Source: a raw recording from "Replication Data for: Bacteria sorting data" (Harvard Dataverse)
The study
Group A Streptococcus is carried by flow through device 1, a microfluidic pillar array that sorts particles by effective size. The deposit holds all videos and images of the bacteria in the device and in batch; other clips show two outlets and an outlet reservoir.

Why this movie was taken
It is one of several short clips of passages along pillar rows, cropped by the authors to about two rows. Their label 'first Dc' probably means the section with the first critical diameter. Flow runs left to right. The large fixed circles are pillars; small moving objects are inferred to be bacteria or clusters. The species is non-motile, so movement is passive; whether the bacteria were alive is not recorded. Top: transmitted light, probably brightfield, 40X. Bottom: the same frames smoothed, with static background and pillar vibration subtracted; mid-grey is no change, dark and bright are optical contrast, faint pillar outlines are artefacts. No fluorescent marker or stimulus is recorded. All 55 frames are shown, from a JPEG-compressed source enlarged 2x. Frame interval, duration, scale, strain and flow rate are unknown.

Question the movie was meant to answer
What path does a bacterium or cluster take relative to the pillar rows, and how is it oriented as it passes?

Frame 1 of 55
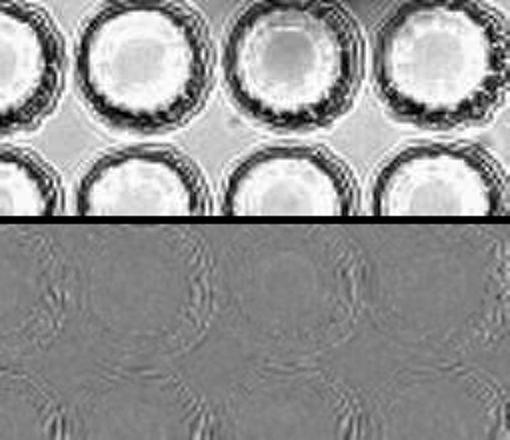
Group A Streptococcus is a non-motile coccus that usually divides along one axis. Daughters that stay joined at their septa form pairs and chains, so cells of similar width can make particles of very different length. The pillar array tests how flow handles those shapes. In DLD generally, each pillar splits the stream. A particle whose effective radius keeps its centre within the first streamline next to the pillar follows the flow and zigzags between rows, while a larger one is bumped along the row. A chain's effective size depends on its orientation: aligned with the flow it can act nearly as narrow as one coccus, but tumbling or turned across the flow it acts larger. The clip should show which path a passing bacterium or cluster takes, and its posture.

At the start, no bacterium can be identified with confidence in the open lane between the two rows, where the background-subtracted view stays an even mid-grey. The faint speck beside the third upper pillar has no clear counterpart there, so it is probably stationary debris or an adhered cell. The same holds for a dark patch on the downstream shoulder of the last lower pillar: it shows in transmitted light but not after subtraction, so it too is probably fixed in place rather than carried by the flow.

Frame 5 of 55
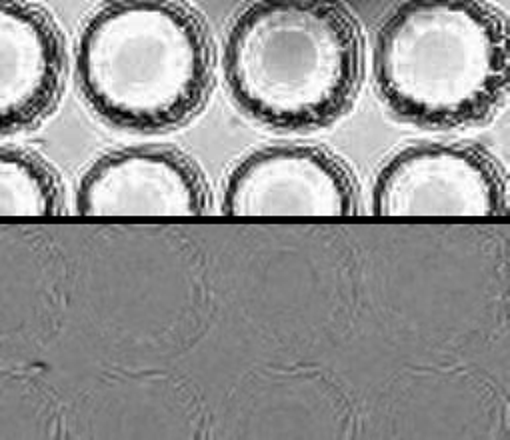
A bacterium or small cluster, carried passively by the flow, has now entered the lane between the two rows. Its contrast first appears faintly at the upstream edge in frame 3, already just past the crest of the first lower pillar, which lies at the border of view. By frame 5 it has moved farther along that pillar's downstream shoulder, advancing roughly a tenth of the pillar spacing per frame at first and about 0.07 by frame 5. Its dark signal is longer along the flow than across it, tilting downward at its leading end in frame 4 and lying nearly flat in frame 5. That suggests a pair or short chain aligned by shear in the narrow gap, though defocus and smoothing prevent counting cocci.

It runs close to the lower pillar, where DLD decides the path: a small effective radius would let it follow the stream down behind this pillar, a larger one would keep it above the row. It has not yet done either. The speck by the third upper pillar stays put, supporting debris or an adhered cell.

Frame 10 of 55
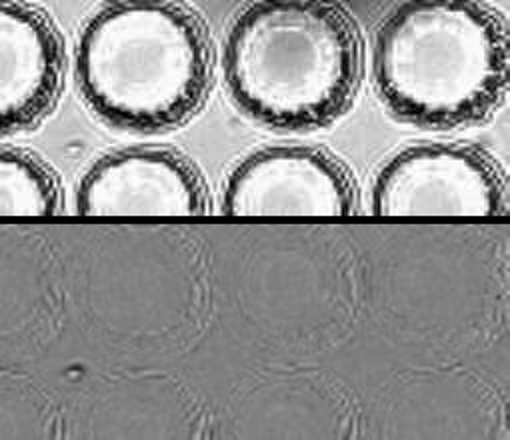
The bacterium or small cluster has left the narrow gap for the wider pore between four pillars, and the flow carrying it has slowed. Its steps shrink from about a tenth of the pillar spacing per frame to roughly a twentieth, as expected when the same stream spreads through a wider opening.

It sinks slightly toward the lower row through frame 8, then holds its level across the mouth of the gap between the first two lower pillars. The particle was probably drawn toward that gap by fluid turning into it, but it has not gone in. It now nears the upstream shoulder of the second lower pillar, which favours staying in the lane, though it could still turn down.

Its flat, elongated signal has become a compact dark arc around a bright spot. The chain may have turned partly out of its flow-aligned posture in the weaker shear, but a shift in height through focus would look similar.

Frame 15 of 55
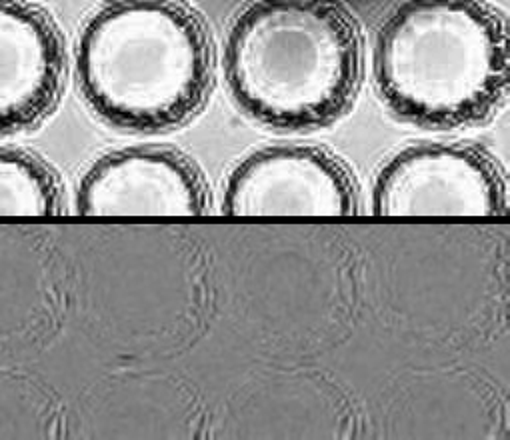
The bacterium or small cluster has stayed above the lower row, passing the opening between the first two lower pillars and entering the narrow gap over the second. It rises gradually from frame 10 to frame 15 as the stream lifts over that pillar's upstream shoulder. Its steps stay near a twentieth of the pillar spacing until frame 13, then lengthen to almost a tenth, as expected where the same flow squeezes through a tighter space.

This fits bump mode, but does not prove it. In DLD generally, even a zigzagging particle passes several pillars before crossing a row, about 20 in one published array (PMC10043002), so the next openings matter. From about frame 13 a second, much fainter spot also drifts downstream above the upper row, at the edge of the crop. It may be a defocused bacterium.

Its compact arc tilts upward at the leading end by frame 12 and becomes paired dark and bright streaks along the flow by frame 15. A pair or short chain has probably been realigned by the converging, shearing flow, repeating its posture at the first pillar. Overlap with pillar-edge fringes could exaggerate this flattening, so the orientation remains tentative.

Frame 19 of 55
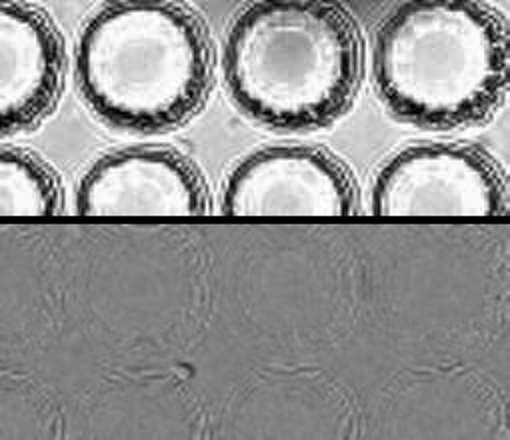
The bacterium or small cluster has cleared the narrow gap over the second lower pillar and is being carried into the next, wider pore. It covers about 0.4 of a pillar spacing in four frames, moving fastest near the constriction around frames 16 to 17, then slowing as the stream spreads. It sinks slightly by frame 19, hugging the pillar's downstream shoulder, probably because some of the fluid there turns toward the next opening in the lower row. It has still not crossed, so this opening is a second test of bump versus zigzag.

Its flat, flow-aligned streaks become a compact dark arc around a bright spot by frame 19, much like its look in the previous pore. The recurrence makes a link to position among the pillars more plausible, such as partial turning as the flow decelerates, but a change in focal height or pillar-edge fringes could also do it. The long streaks trailing it are probably pillar residue, since similar ones lie over the other lower pillars, and should not be read as chain length.

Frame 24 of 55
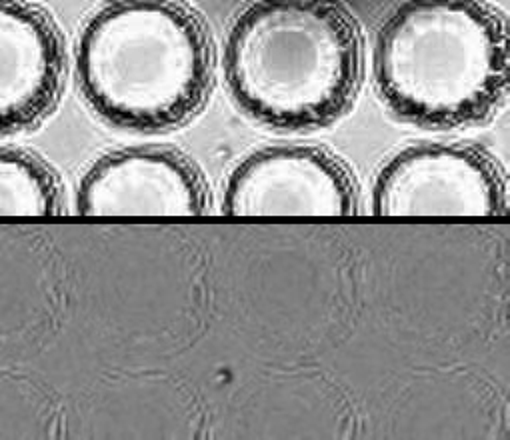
The bacterium or small cluster is crossing its second opening in the lower row without being drawn through it, but it runs nearer that row than in the first. It sinks until about frame 23, then holds its level past the middle of the opening. Measured from the slightly rising line of lower pillars, the bottom of this dip is 0.04 to 0.05 of a pillar spacing closer than the first one. Its steps fall from about 0.07 of a spacing to just under 0.05 by frame 22 and stay there, as the stream spreads in the pore. The particle probably still sits outside the fluid being diverted downward here, which fits bump mode, but its approach to the row keeps a later zigzag crossing open.

In clear fluid it remains a compact bright spot with a dark arc. The arc now lies on the downstream side, where in the first pore it lay above the spot, and it keeps that side throughout. A pair could have turned between the pores, though a change in focal height would look similar. The roundness fits a single coccus, a pair or a tight cluster better than a long chain, unless a chain is standing nearly end-on. Faint spots keep drifting past above the upper row.

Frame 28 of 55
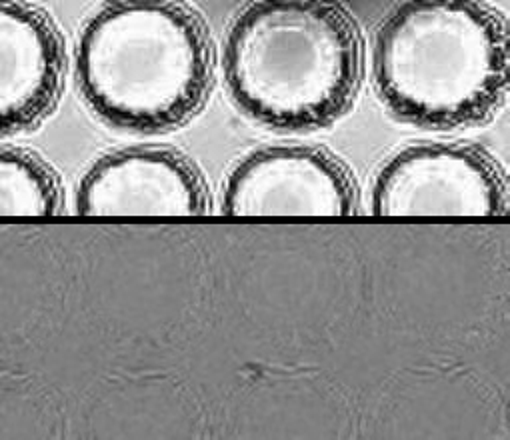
The flow has carried the bacterium or small cluster past the second opening in the lower row without drawing it through, and is now lifting it over the upstream shoulder of the third lower pillar. It covers about 0.2 of a pillar spacing in four frames, holding its level through frame 25 and then rising slightly. Its steps lengthen only to about 0.05 of a spacing by frame 28 as the stream begins to converge. The rhythm repeats its approach to the second pillar, but along a line roughly 0.07 of a spacing nearer the row. It is still above the lower row after two openings, as in bump mode, yet the closer path is also what a particle heading for a later zigzag crossing would show.

The compact signal stretches along a rising line by frame 26, then its dark part hooks over the bright spot in frame 27 before breaking into streaks. A short chain or pair may be turning along the deflected stream, but fringes at the pillar edge could reshape a coccus's signal similarly. The long streaks ahead match residue above the other pillars, so they are not evidence of chain length.

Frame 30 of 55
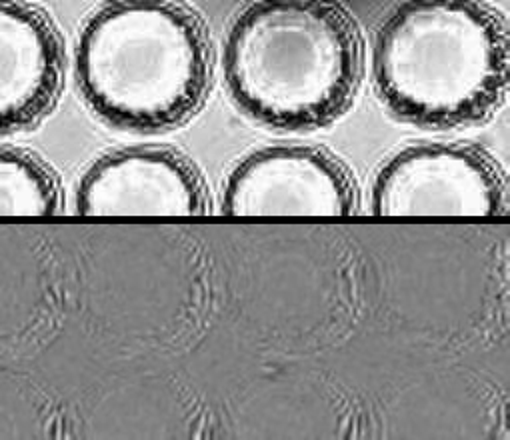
The flow is carrying the bacterium or small cluster into the narrowest part of the gap over the third lower pillar, and it stays above the row. It advances about 0.06 of a pillar spacing per frame, faster than in the pore behind it, and reaches a point just upstream of the pillar's crest. The rise seen earlier has levelled off, as expected where streamlines run nearly parallel to the lane. It travels close to the lower pillar, roughly 0.06 of a spacing nearer than at the matching point of the second, although edge fringes make that figure approximate. The next opening will be the third test of whether it crosses.

The long streaks ahead of it fade by frame 30, as they do over the neighbouring pillars, which confirms they were pillar residue. What remains is a short bright and dark signal, modestly longer along the flow than across it. That fits a pair or short chain aligned by shear, but pillar-edge fringes could flatten a single coccus's signal similarly, and no separate cocci are resolved.

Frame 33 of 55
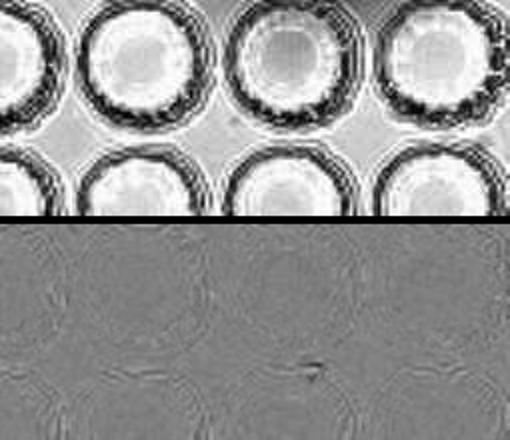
The flow has carried the bacterium or small cluster over the crest of the third lower pillar and onto its downstream side, still above the row. It passes the crest at about frame 31 and covers nearly 0.3 of a pillar spacing in three frames. This pace, roughly double that in the pore behind, fits the same stream squeezing through the constriction. Its level hardly changes, so the sinking seen beyond the second pillar has not yet begun here. It is about to meet its third opening, where fluid turning downward will again test whether it stays in the lane.

Its signal is flat and faint in frame 31, then becomes a dark bar over a bright core, with a small dark hook below by frame 33. A pair or short chain could be starting to tilt in the changing shear, but pillar-edge residue strengthens along all the lower pillar tops at the same time, so the hook is weak evidence of rotation.

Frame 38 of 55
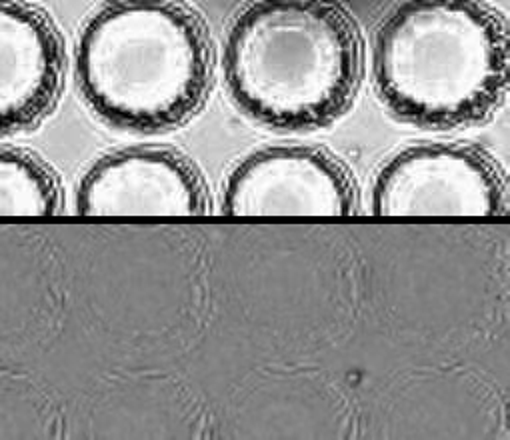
The flow has carried the bacterium or small cluster off the third lower pillar and into its third pore, where it slows and sinks, as it did in the two before. Its steps shrink from nearly 0.08 of a pillar spacing to about 0.04 by frame 38 as the stream spreads. The sinking ends around frame 37, leaving it about 0.03 of a spacing nearer the line of lower pillars than in the second pore, its closest approach so far. It then holds its level almost to the middle of the opening, so the fluid turning down there has not yet captured it. A third refusal would be consistent with bump mode, but its steady approach to the row is a reason for caution, and it still has to pass the far half.

Away from the pillar edge, the flat streak of frames 33 and 34 becomes a compact bright core with a dark, nearly round rim, also visible in transmitted light. This favours a single coccus, a pair or a tight cluster over a long chain lying in the plane. The hook in frame 33 was therefore probably fringe overlap rather than rotation, although an end-on chain or a change in focal height remains possible. A fainter spot is meanwhile crossing the pore above the upper row without dropping between its pillars.

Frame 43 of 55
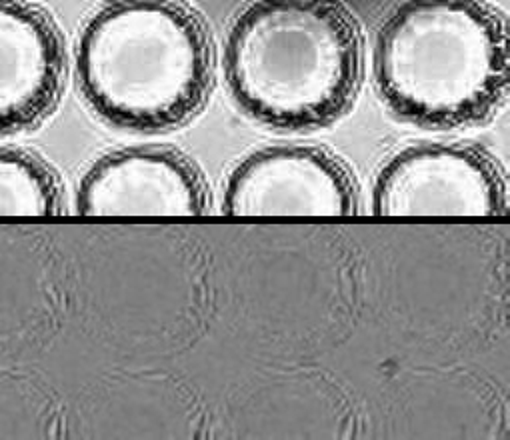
The flow has carried the bacterium or small cluster past the middle of the third opening in the lower row without drawing it through, and is now lifting it toward the upstream shoulder of the fourth pillar. It covers over 0.2 of a pillar spacing in five frames, with steps near 0.04 to 0.05. The rise begins about frame 40, soon after mid-opening, and by frame 43 it stands slightly farther from the row than at the matching point before the third pillar. Its approach to the row has thus stopped, at least for now. Three openings passed this way remain consistent with bump mode. In DLD generally, though, a zigzagging particle nears the row pillar by pillar before crossing, and this one had been doing so, so a longer-period crossing is still possible.

Through frame 42 the particle keeps a compact bright core and dark rim, with no clear elongation or tumbling, favouring a coccus, pair or tight cluster. By frame 43 its core fades into an irregular dark patch. A pair could be turning, but fringes at the nearby pillar edge or a focal shift explain this equally well.

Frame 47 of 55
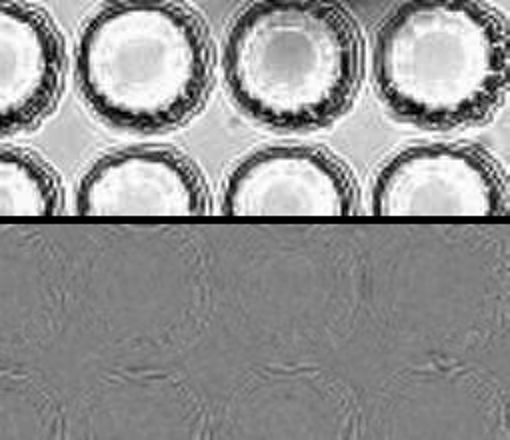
The bacterium or small cluster stays above the row as it reaches the fourth lower pillar. The converging stream lifts it off the upstream shoulder until about frame 45, then carries it nearly level to the crest by frame 47. It covers about a third of a pillar spacing in four frames, with steps lengthening from about 0.06 of a spacing to roughly 0.1, though the pillar's edge makes the last positions uncertain. It rides about 0.04 of a spacing farther from the row than over the third crest, reversing the earlier approach. A particle pushed outward by the pillar could do this, as in bump mode, but the edge fringes allow only a tentative reading. Reaching this crest completes its passage of the third opening; a zigzag with a longer period is not excluded.

The irregular patch of frame 43 flattens into a dark bar over a bright streak by frame 45, then becomes an oblique signal sloping down at its leading end in frame 47. A pair or short chain could be aligning and then tilting in the shear. However, pillar-edge residue appears over the other lower pillars too, so this is weak evidence of rotation.

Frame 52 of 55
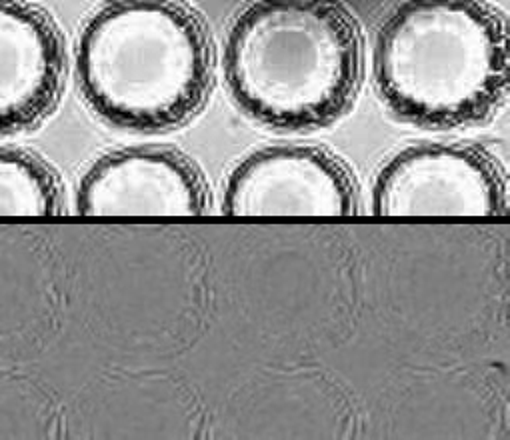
The flow has carried the bacterium or small cluster off the crest of the fourth lower pillar and onto its downstream shoulder, still above the row. Its steps reach about 0.1 of a pillar spacing after frame 48, then shorten to about 0.05 by frame 52 as the stream spreads into the next pore. It sinks only slightly, so any fluid turning down here has not drawn it in. It enters this pore about 0.05 of a spacing farther from the row than it entered the third, so it has kept the distance gained at the last pillar. That fits bump mode better than a steady drift toward a crossing, but the fourth opening lies largely beyond the downstream edge of view, so its outcome there will probably not be seen.

The bright streak beneath a dark bar in frames 48 and 49 becomes an oblique dark spot in frame 50, then a dark hook and finally a short wedge pointing downstream. A pair or short chain could be tilting as the shear changes, but a height shift could reverse contrast too, and pillar fringes and the image border make the final shape unreliable. Another faint spot passes above the upper row meanwhile.

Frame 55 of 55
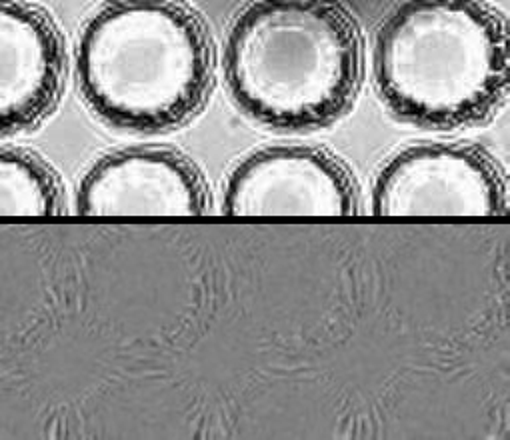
The flow carries the bacterium or small cluster out of view as it enters its fourth pore, still above the lower row. Its dark wedge reaches the downstream edge in frame 53, only a partial dark rim around a brighter core remains in frame 54, and no clear signal is left by frame 55. It sinks slightly on the way out, as it did after earlier pillars, but its path at the fourth opening goes unseen.

Across the clip it passed three openings without crossing. Within the lane it moved nearer the lower row at each of them, then came off the fourth pillar farther out again. The path is consistent with bump mode, meaning an effective radius above the local critical size, but three openings are too few to exclude a longer-period zigzag. The return of a rim and core as it leaves the pillar edge suggests that frame 52's wedge owed more to fringes or focus than to tilting. A coccus, pair or tight cluster still fits best, and its orientation in the narrow gaps remains unresolved.

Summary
Group A Streptococcus is non-motile, so flow carries its cocci, pairs, chains or clusters. In DLD generally, a particle with a small effective radius eventually follows the fluid diverted between pillars, while a larger one is bumped along the row.

One clear particle, inferred to be a bacterium or small cluster, appears faintly in frame 3, just past the first lower pillar's crest. It passes the second around frames 15–17, the third at about 31 and the fourth around 47. Between them it passes three openings (about frames 6–13, 19–26 and 35–43) without entering the lower row's gaps, then leaves in frames 53–55. A few much fainter spots drift downstream above the upper row (the clearest in frames 13–44) and are not seen to cross it either. Time in seconds is unknown.

In each pore the particle slows to about 0.04–0.05 of a pillar spacing per frame, then speeds up to about 0.08–0.13 in the gaps, as the stream spreads and converges. It sinks beyond each pillar and rises before the next. It usually looks compact in the pores and flattened over pillars.

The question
The movie answers the path partly and the orientation poorly. The particle stays above the lower row through three complete openings (frames 5–47), consistent with bump mode and with the authors' label, "displaced". That alone is weak proof, because zigzag periods can be long: 20 pillar columns in one published array (PMC10043002). Measured from the line of lower pillars, which rises slightly downstream, the particle comes about 0.04 of a spacing closer in the second pore than in the first, and about 0.03 closer again in the third. It then rides farther out over the fourth pillar (frames 45–52). The return outward favours bumping over a drift toward crossing, but fringes limit the measurement and the fourth opening is out of view.

In open pores (frames 9, 24 and 38) it is compact, without clear tumbling, favouring a coccus, pair or tight cluster. In another clip of the deposit, a larger, elongated particle visibly changes angle as it moves through the pores. Flow-aligned streaks in the gaps (frames 15 and 30) could show shear alignment, but pillar fringes prevent a firm reading.

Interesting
The particle looks compact, although this species often forms chains. It could be a coccus, pair or clump. Most strains make a hyaluronic acid capsule (PMC7374061), though M4 strains lack it (PMC4231703); if this one has it, the capsule might enlarge its effective size without adding contrast. Compactness is moderately certain; the capsule's role is a guess. Compare capsule-deficient or hyaluronidase-treated cells of matched chain length, imaged with a membrane dye.

In clear fluid the dark arc around the bright core changes side from pore to pore: above it in frame 9, downstream in frame 24, almost a full ring in frame 38. A pair could have turned, or the particle could have changed height, altering the shear it meets. A turn that pushed its centre away from the pillar could also explain the shift outward at the fourth pillar. The change is visible, but its cause is very uncertain. Fluorescent septa and fast imaging at several focal heights could separate these.

A speck beside the third upper pillar stays put throughout, as does a dark patch by the fourth lower pillar, while the moving particle passes close to the lower pillars without lasting arrest. Either could be an adhered coccus, but debris is as likely. Specific antibody staining would identify them; comparing coated pillars or adhesin mutants would test attachment.

